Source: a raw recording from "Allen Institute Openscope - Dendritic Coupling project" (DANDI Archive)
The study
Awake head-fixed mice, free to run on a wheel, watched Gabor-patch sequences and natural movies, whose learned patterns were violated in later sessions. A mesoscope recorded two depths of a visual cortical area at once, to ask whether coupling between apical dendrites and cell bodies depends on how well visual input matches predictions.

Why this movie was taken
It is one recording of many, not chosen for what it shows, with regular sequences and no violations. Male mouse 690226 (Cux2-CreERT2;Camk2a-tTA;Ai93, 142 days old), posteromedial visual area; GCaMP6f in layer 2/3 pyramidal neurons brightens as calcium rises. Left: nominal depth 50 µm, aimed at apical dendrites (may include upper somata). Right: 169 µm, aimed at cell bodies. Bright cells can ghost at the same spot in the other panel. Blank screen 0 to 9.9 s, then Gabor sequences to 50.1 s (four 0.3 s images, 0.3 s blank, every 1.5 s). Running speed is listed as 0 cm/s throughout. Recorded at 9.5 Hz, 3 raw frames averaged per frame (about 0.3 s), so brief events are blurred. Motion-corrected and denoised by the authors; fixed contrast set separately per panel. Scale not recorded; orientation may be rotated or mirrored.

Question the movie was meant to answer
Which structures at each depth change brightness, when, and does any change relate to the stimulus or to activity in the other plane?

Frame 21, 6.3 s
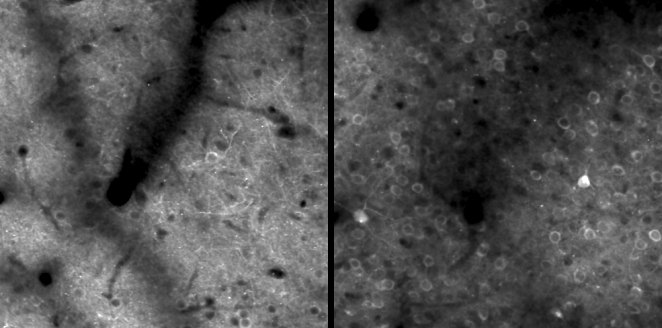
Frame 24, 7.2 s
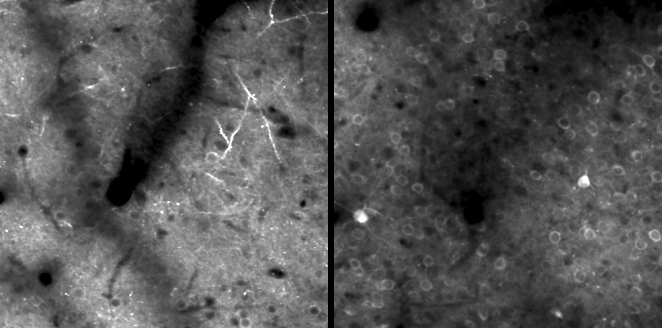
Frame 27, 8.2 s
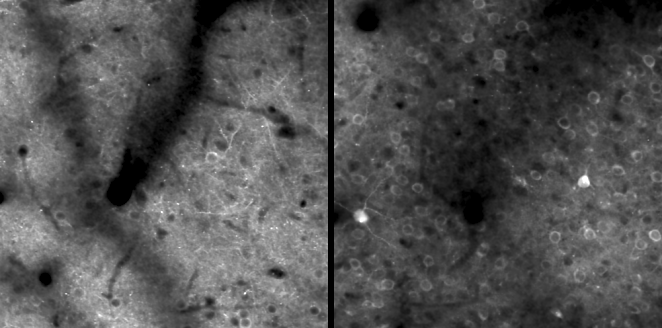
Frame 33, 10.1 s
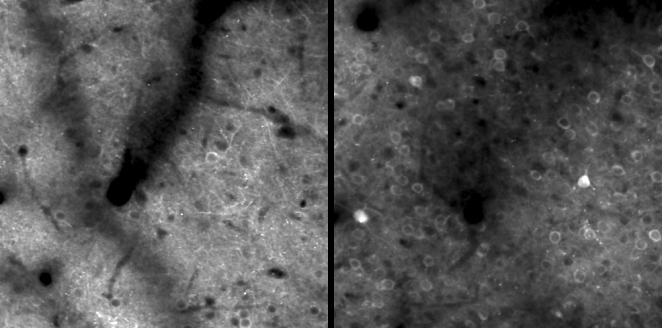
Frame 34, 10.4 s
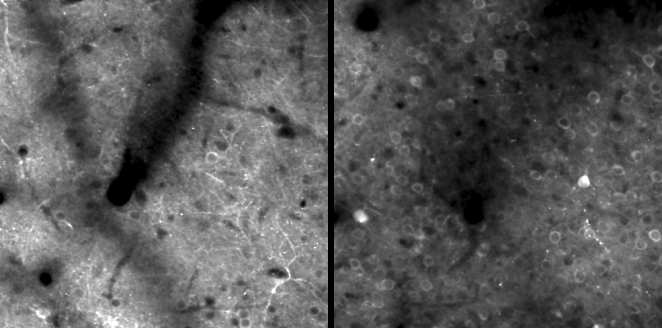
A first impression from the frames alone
The ratio of dendritic to deep signal changes between events in the candidate cross-depth neuron. Seen: from 14.5 to 18.0 s the shallow branches and the deep glow are both clearly active. At 47.0 s the same shallow branches are intense but the deep neurites and glow brighten only weakly. Inference: this could be variable dendrite-soma coupling, which is the study's target: a mainly dendritic event in one case, repeated somatic spiking in the other. A single event against a burst that accumulates slow somatic calcium could give the same result, as could axial movement.

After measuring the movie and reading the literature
Shared calcium events vary unevenly across depths
One probable neuron lit up at both depths in all seven of its events, but how bright each part became changed from event to event by more than measurement noise; whether focus drift, the number of spikes or true dendrite-to-soma coupling causes this cannot be told from this movie.

Two things limit this report. The tests that would decide the cause cannot be run: no z-stack, no axial tracking, no spike record, a soma out of focus, and only 0.3 s means. And the explanation I favoured first, slow indicator build-up in the soma, came out wrong.

What is seen. In one candidate neuron, 7 of 7 events appear in shallow branches, left deep neurites and the deep glow, with shallow-to-neurite correlations near 0.9. The same set lights up together in 2 of 2 further sessions of this mouse. Optical ghosting is about 2% and the shapes do not match by any rigid offset. That this is one cell is inference.

The first reader is right that the ratio changes. On unclipped pixels a constant deep-to-shallow ratio is rejected far beyond noise, over all seven events and within the four burst events. At 47.0 s the left deep neurites and glow are low against the later burst events. But the description is too simple. The proximal neurites are not low, and a lower deep branch is higher than in the burst, so pooled deep dendrites rise slightly. Shallow brightness at 47.0 s was exaggerated by clipping. And 47.0 s resembles 13.0 s, the event that opens the supposedly coupled burst.

Shallow sister branches also change relative to one another beyond noise. Shallow-to-deep scatter is nevertheless larger in every comparison in this movie: 0.44 against 0.20 over all events, 0.31 against 0.26 in the burst. That counts against a reading in which nothing separates the planes. In rec_15985571, three events do not show the excess unless one shallow branch is left out.

Cause. Glow increments grow through the burst (190, 444, 481, 360) where a linear kernel predicts decline, and seven other kernel variants also fail at 17.7 s. Static texture drifts, with the burst, 3.8 s and 47.0 s at different states, and focus may explain the loss of distal segments; but the ratio does not follow drift rank, and it changes within the burst. More spikes per event, branch-specific back-propagation, overlapping processes and true variation in coupling all remain open.

Literature. PMC6821494 already describes global events in layer 2/3 neurons and leaves room for local amplitude modulation during them; PMC6974354 shows strong but asymmetric coupling in layer 5. No paper on this dataset was found. What is left is one unresolved example in PM. It does not show that coupling varies, and it does not exclude it.

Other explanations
1. Variable dendrite-soma coupling, 47.0 s mainly dendritic (first reader). For: glow -0.67 +/- 0.08 and left neurites -0.27 +/- 0.05 against the later burst events; within-burst changes at stable drift index. Against: lower deep branch +1.25; proximal neurites unchanged; 47.0 s matches 13.0 s, the event that opens the burst. About 15%.
2. More spikes in later burst events raising glow and deep dendrites more than proportionally. For: glow increments 190, 444, 481, 360 against shallow 1.05, 1.68, 1.31, 0.70; Against: 3.8 and 34.7 s are small but have high deep ratios; power models do not improve the fit (R2 0.84-0.91). Contributor about 35%.
3. Axial motion. For: drift index, deep pattern correlation with 14.5 s falls to 0.69 at 47.0 s (0.80-0.85 at 3.8, 13.0, 16.1 and 17.7 s, 0.76 at 34.7 s), distal loss. Against: Spearman -0.09; ratio changes inside the burst. Contributor about 60%, sole cause about 10%.
4. Slow indicator accumulation or display clipping alone. Against: kernel test above; deep regions never clip and unclipped pixels still give changing ratios. About 5%.
5. Overlapping cells, including another process in the lower deep region: in rec_15985499 that region has events of its own. Could explain the lower branch at 47.0 s; about 25% for that branch, about 10% for the whole set being two cells.
6. Crosstalk. Best rigid match of shallow and deep maps r 0.29, zero offset 0.09; deep coupling at shallow pixels 0.022 against 0.004 around them, so a ghost of about 2%. Cannot produce the effect; about 1%.

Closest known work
Nearest: PMC6821494 (opened, passages). Layer 2/3 neurons, soma plus up to 300 um of dendrite: most dendritic transients coincide with global events; local amplitude modulation during global events is stated as not precluded, and task-related amplitudes vary by branch. Same: global events with branch-dependent amplitude. Differs: motor cortex, task, traced arbor, many neurons.
PMC6974354 (opened, passages): V1 layer 5, soma to tuft; strong, asymmetric coupling, distal-only events almost absent. Differs: layer, area, traced cells.
PMC8979587 (opened, passages): slice layer 2/3; spikes give calcium in some branches and not sisters. Differs: ex vivo, branch identity rather than event.
PMC13050696 (opened, passages): review of variable back-propagation, mainly layer 5 and CA1.
PMC10860604, PMC10192216 (opened, passages): unmatched soma and dendrite populations.
Left as new: only one example in PM at two simultaneous depths, with its cause unresolved.

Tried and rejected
My first draft blamed slow glow accumulation and called the result an artefact; the kernel tests contradict this and it is withdrawn. The claim of a near-constant ratio is withdrawn for the same reason (chi2 578). Non-negative deconvolution left zero residual and was not used. Lateral motion rejected. Drift as sole cause rejected (Spearman -0.09). Crosstalk rejected by offset and gain tests. Stimulus dependence not testable: one blank event, six during Gabors. Projection, averaging or excerpting: ratios use single-frame values, not projections. The 3-frame average (0.3 s) could alter peak ratios because neurites decay faster than glow; summing frames narrows but does not remove the shallow-deep excess. The 50 s excerpt limits N to seven. The authors' denoising could reshape weak signals and cannot be checked. The 8-bit contrast clips shallow pixels and was handled by dropping them.

